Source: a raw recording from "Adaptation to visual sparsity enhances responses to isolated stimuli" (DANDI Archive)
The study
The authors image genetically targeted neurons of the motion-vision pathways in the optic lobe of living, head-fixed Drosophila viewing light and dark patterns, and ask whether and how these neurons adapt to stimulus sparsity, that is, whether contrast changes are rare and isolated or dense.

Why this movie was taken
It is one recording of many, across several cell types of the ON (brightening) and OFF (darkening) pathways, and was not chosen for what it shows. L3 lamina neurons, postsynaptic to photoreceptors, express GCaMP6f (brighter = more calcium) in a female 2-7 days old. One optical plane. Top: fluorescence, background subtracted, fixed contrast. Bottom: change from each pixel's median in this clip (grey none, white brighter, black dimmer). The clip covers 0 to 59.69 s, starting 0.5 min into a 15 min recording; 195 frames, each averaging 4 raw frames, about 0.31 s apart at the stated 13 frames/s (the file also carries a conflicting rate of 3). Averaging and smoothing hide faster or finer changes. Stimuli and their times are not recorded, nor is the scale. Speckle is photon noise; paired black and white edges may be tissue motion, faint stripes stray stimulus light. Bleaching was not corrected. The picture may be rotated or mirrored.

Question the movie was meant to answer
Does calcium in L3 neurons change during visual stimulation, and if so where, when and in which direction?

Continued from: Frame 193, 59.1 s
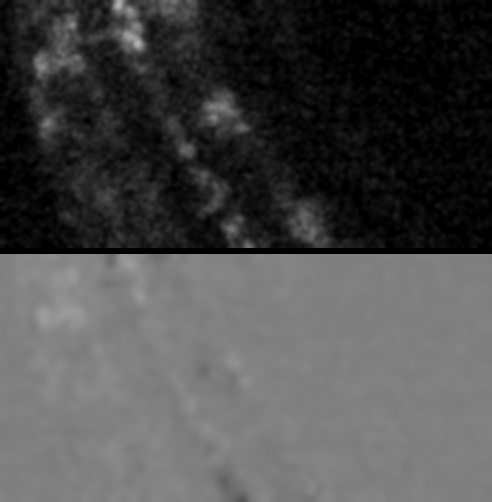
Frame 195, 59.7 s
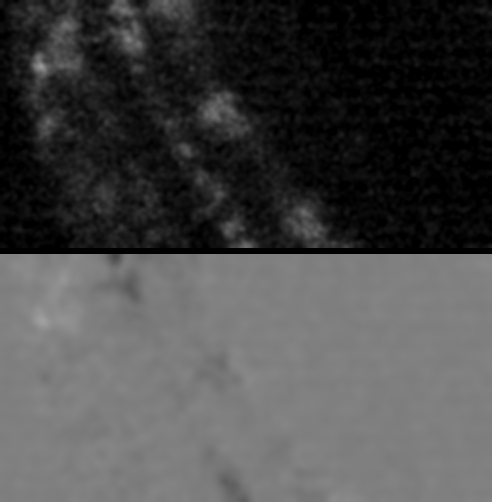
L3 terminals finish clearing the fourth upward sweep, and the upper end now follows the lower end below its median. The lowest terminals stay dim throughout, while the upper swellings and side process have lost their faint excess by 59.4 s and are darker still at 59.7 s. Returning light overshooting the histamine hyperpolarization column by column would give this order. However, much of the row was almost as dim at 56.3 to 56.9 s, before the sweep, and the nearer clump also dims slightly, so a return to a lowered resting level, with some focus shift, is the simpler reading.

The diffuse tissue beyond the side process remains modestly raised, mostly at its outer margin, while the upper row is dim. It outlasts the terminals, as it did after the second downward sweep, so uniformly faster axonal calcium handling remains a poor explanation.

Over the clip, L3 calcium mainly rises, as sweeps in both directions or row-wide, with rests between. Darkening is the likely cause, but the missing stimulus record leaves that untested.

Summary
L3 lamina neurons carry luminance signals from photoreceptors to column-by-column terminals in medulla layer M3. From other work, they hyperpolarize to light onset, depolarize to light offset and show sustained calcium in the dark [PMC8967382]; the light response runs through histamine-gated chloride channels. Here the beaded row, probably L3 terminals, began above its median and dropped within 1.2 s. Calcium then crossed the row as brief waves: upward, from the field's lower edge, at about 11 to 12.6, 17.8 to 19.4, 50.8 to 52.3 and 57.2 to 58.8 s, and downward at about 28 to 28.9 and 38 to 40 s. Each wave took roughly 0.4 to 0.8 s to cross, and clearing generally followed the order of onset. A longer row-wide elevation began at 29.5 s, declined slowly and collapsed by 32.9 s. Between events the terminals rested near or below median, for about ten seconds before 50.8 s. Neighbouring columns were probably released from inhibition in turn by dark features moving in either direction, while the row-wide elevation may reflect darkening across all of them.

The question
The movie answers this partly. Calcium in the putative L3 terminals clearly changes: strong rises travel along the row at 11.1 to 11.7, 17.8 to 18.8, 28.3 to 28.9, 38.2 to 38.5, 50.8 to 51.4 and 57.2 to 58.2 s, and the row rises together at 29.5 s; it is also raised, and already falling, at 0 s. The nearer clump hardly follows, so bleaching or refocusing cannot explain these events. Decreases are mainly returns to rest; dips below median are weak and mixed with tissue movement and focus change. Reversing direction and irregular gaps favour visual drive, but without stimulus times neither that nor the darkening sign is shown here. In another L3 recording of this dataset, calcium repeatedly dipped at the clip times when ON-pathway Mi1 and Tm3 cells flared in other flies; if those flies saw the same sequence, light lowers L3 calcium. Adaptation to sparsity cannot be judged.

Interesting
First, the row produced both brief sweeps and an elevation of about three seconds that declined before collapsing, more in one upper swelling than in the lower terminals. L3 terminals may combine transient and sustained responses, or the stimulus simply differed in duration. The two time courses are clear, their cause is not. Dark steps of varied length, with recorded timing, would test this.

Second, the lowest terminals sat about a quarter below median after the 18 s sweep (19.4 to 22.5 s) and again after the 58 s sweep. Returning light might overshoot the hyperpolarization, but equal dips occurred at 47.4 to 50.2 s and 56.3 to 56.9 s without a sweep just before, so focus or a shifting resting level is likelier. Repeated trials with a calcium-independent second fluorophore, plus voltage imaging, could separate these.

Third, the diffuse patches join the sweeps with shifting lead and lag. In the long elevation they jump almost as strongly at 29.5 s, then relax while the lower terminals hold; the nearer clump hardly responds. The patches may be L3 axons with more transient calcium, and the clump another compartment or cell. The mismatch is moderately sure, the identities unsure. Single-cell labelling and receptive-field mapping would resolve them.

